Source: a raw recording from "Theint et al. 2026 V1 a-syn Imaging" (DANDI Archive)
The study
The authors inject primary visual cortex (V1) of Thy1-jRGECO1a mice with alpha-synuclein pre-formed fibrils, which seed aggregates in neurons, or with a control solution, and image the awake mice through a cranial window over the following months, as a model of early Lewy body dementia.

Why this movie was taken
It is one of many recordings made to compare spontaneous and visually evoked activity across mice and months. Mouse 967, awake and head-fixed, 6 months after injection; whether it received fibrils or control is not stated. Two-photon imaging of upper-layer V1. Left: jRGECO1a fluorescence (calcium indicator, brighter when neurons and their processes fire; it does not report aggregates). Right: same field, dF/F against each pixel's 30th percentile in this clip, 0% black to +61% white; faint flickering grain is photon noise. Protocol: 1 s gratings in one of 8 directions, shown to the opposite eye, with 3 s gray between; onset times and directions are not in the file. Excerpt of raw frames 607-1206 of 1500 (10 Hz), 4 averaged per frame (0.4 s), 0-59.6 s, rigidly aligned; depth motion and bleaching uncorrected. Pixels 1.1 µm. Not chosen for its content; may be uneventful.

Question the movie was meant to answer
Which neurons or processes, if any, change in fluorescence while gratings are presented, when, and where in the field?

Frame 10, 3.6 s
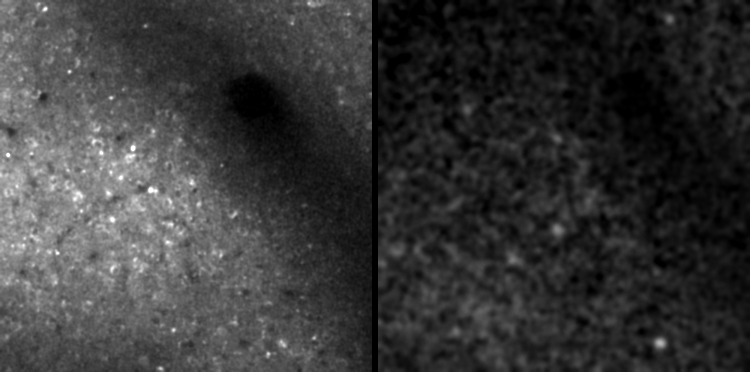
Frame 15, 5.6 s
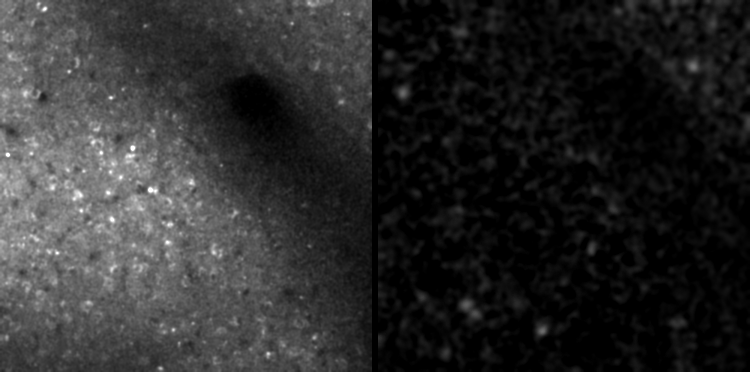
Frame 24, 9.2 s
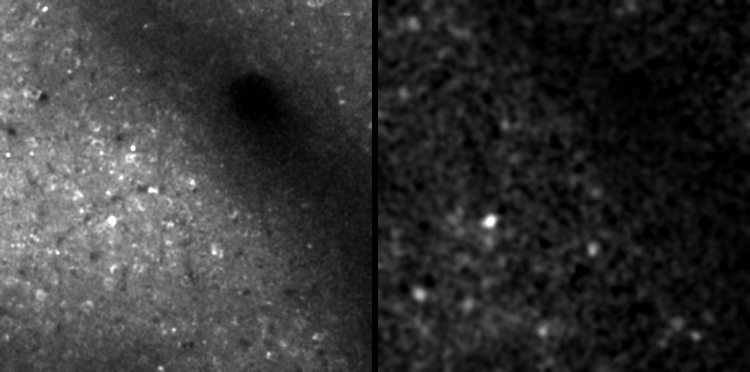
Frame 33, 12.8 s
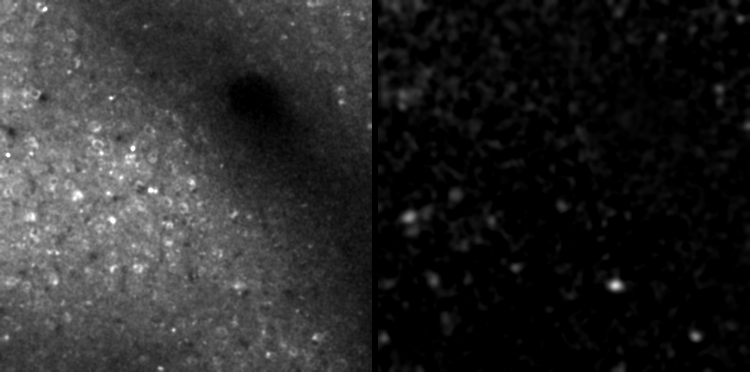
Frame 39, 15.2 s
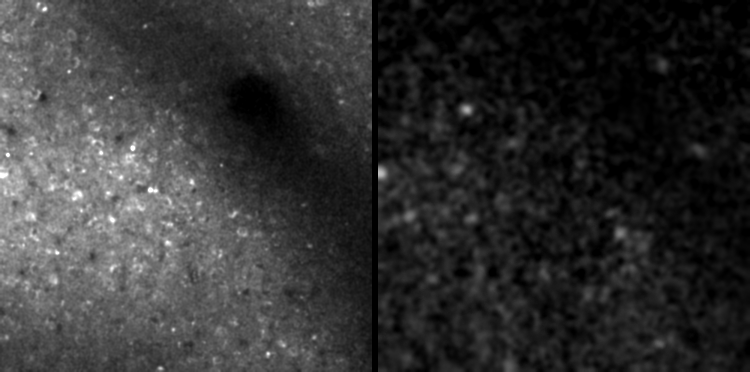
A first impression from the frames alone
One neuron repeatedly builds late in the 4 s cycle and stops near the cycle boundary. The same site is raised at 3.6, 11.6, 31.6, 39.2, 47.6, 51.6 and weakly 59.6 s, so most of its events fall 3.2-3.6 s into the 4 s cycle. By the notes it climbs from 30.4 to 31.6 s and is gone at 32.0 s, builds from 51.2 to 51.6 s and is gone by the next frames, and lasts to 39.6 s but not 40.0 s. A build-up cut off at the boundary differs from a brief onset or offset burst. It could be ramping before a predictable stimulus, release during gray followed by grating suppression, or an ordinary grating response if onsets fall earlier in the cycle than the summary assumed. Activity at 18.0 and 57.6 s does not fit, and the site was matched by eye on selected frames.

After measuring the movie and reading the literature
A visual neuron active during gray, quiet afterwards
One nerve cell in a mouse's visual cortex was more active late than early in 14 of 15 four-second stimulus cycles, most likely because striped patterns silence it, a known type of visual response and not good evidence that the mouse anticipates the stimulus.

The deciding test, alignment to logged gratings, cannot be run: the file has no onset times. What follows separates what is seen from what is inferred.

The study shows a 1 s grating every 4 s. The first reader saw one soma that seemed to build up late in each cycle and stop at the boundary. The site exists: in every quoted frame it lies within 2 pixels of (282, 343), on a soma-sized body.

Over the whole clip its neuropil-corrected activity is higher late than early in 14 of 15 cycles. It is near zero from 0.4 to 1.6 s and raised from 1.6 to 4.0 s. The lock survives removing the three largest cycles (p = 0.013) or the 28-36 s population burst, splitting the clip, and omitting neuropil correction. Of 8 cycles that end above 20%, 7 fall sharply in the next bin. The repeated ramp is not established: only 5 of 15 cycles climb clearly, and the mean slope is marginal without three of them (p = 0.053). The reader also missed several events.

The cell is not alone. In this field 34 of 150 active sites follow the 4 s cycle, against 0-4 at other periods and 2 of 150 in the same mouse facing a black screen. Identically processed, that control rules out averaging or excerpting as the source of the lock, though 0.4 s averaging could shape a ramp. Four other grating movies also contain locked sites, and two opposed groups are significant in 4 of 5 grating movies.

Which group the grating drives is inferred. In this field the early group is narrower and steeper (p = 0.037, 0.032) and the field brightens with it. The target stays raised for about 2.4 s, longer than a grating, rises slowly and falls abruptly. The simplest reading, about 70%, is a neuron active in gray and suppressed by gratings. Against it, direction selectivity does not separate the groups, and in mouse 408 the field follows the broader group. An ordinary response with earlier onset keeps about 22%.

Anticipation is not supported. Fixed intervals cannot separate prediction from recovery. Gray-period ramps are already described in layer 2/3 of V1, present at baseline (PMC10849505), and in medial visual cortex, where they persist with random intervals and are reset by the next stimulus (PMC13496207). The source preprint could not be opened. Mechanism, cell type and any link to alpha-synuclein are untested. This is one likely example of a known response type; the stimulus log would settle it.

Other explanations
1. Ordinary grating response with onset earlier in the cycle (about 2 s or later), early group being OFF cells: about 22%. For: no log; tuning does not separate the groups; three strong cycles of 15 could be preferred directions; 408's field signal follows the broader group. Against: elevation starts at 1.6 s and lasts about 2.4 s, longer than the grating; late > early in 14 of 15 cycles; the early group is narrower and steeper (p = 0.037, 0.032).
2. True anticipatory ramp: about 3%. For: positive mean slope, abrupt end. Against: slope above 3% per bin in 5 of 15 cycles; fixed timing cannot separate prediction from recovery; controlled studies find such ramps at baseline and with random intervals.
3. Late OFF or rebound response to the preceding grating: about 4%. Against: largest in the last bin before the boundary.
4. Artefact: about 1% for the phase lock. Averaging 4 frames and the 30th-percentile baseline cannot create a 4 s lock; 34 of 150 sites lock at 4 s but 0-4 at other periods, and 2 of 150 in the black-screen movie processed the same way. Averaging could disguise bursts or a fast step as a ramp, and blurs the stop by up to 0.4 s. The excerpt has only 15 cycles, under two repeats of 8 directions. Frames 76-86, which hold the largest climb, match the mean image worst, so its amplitude and shape are less trustworthy.

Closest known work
Nearest: PMC10849505 (opened): layer 2/3 mouse V1, passive oriented-grating sequences with 800 ms gray. A subpopulation ramps to the end of gray, is present at baseline and does not change significantly with training. Same area and general shape; differs in interval, stimuli and known timing.
PMC13496207 (opened): medial visual (PM) and parietal cortex of passive mice. Stimulus-inhibited 'ramp-up' cells (17-24% of excitatory visual-cortex cells in three paradigms) rise through gray until reset by the next stimulus, keep rising about 4 s, occur with random intervals, and are attributed to recovery and not prediction. Differs: not V1, GCaMP8f, 0.2 s audiovisual static gratings.
PMC7043888 (opened): VIP cells ramp between familiar images and are suppressed at onset; such cells are rare among excitatory neurons (about 0.4-1.4% suppressed). Differs: task, cell type, natural images.
PMC8643497 (opened for keywords only; only references returned): in vivo alpha-synuclein cortical dysfunction after striatal seeding; no overlap found.
Left as new: nothing beyond one more, unverified example with a red indicator in a fibril/control cohort.

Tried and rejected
Direction selectivity as the mark of the grating-driven group: sparsity does not differ in the main movie (p = 0.35), so this argument was dropped. Light leak as onset marker: a cycle-locked dark-pixel pulse exists but is mixed with proportional tissue signal. Matching the cell across months: correlation peaks 0.08 and 0.18 at implausible shifts, rejected. Fixing onset from recording start: group phases differ between files. Unusually fast shut-off: other sites fall to a median 0.40 and lower quartile 0.27 of peak in one bin, so most of the target's falls are near the field's range. Group counts vary slightly by run (34 or 31 sites in the main movie) with site margins and permutation draws.

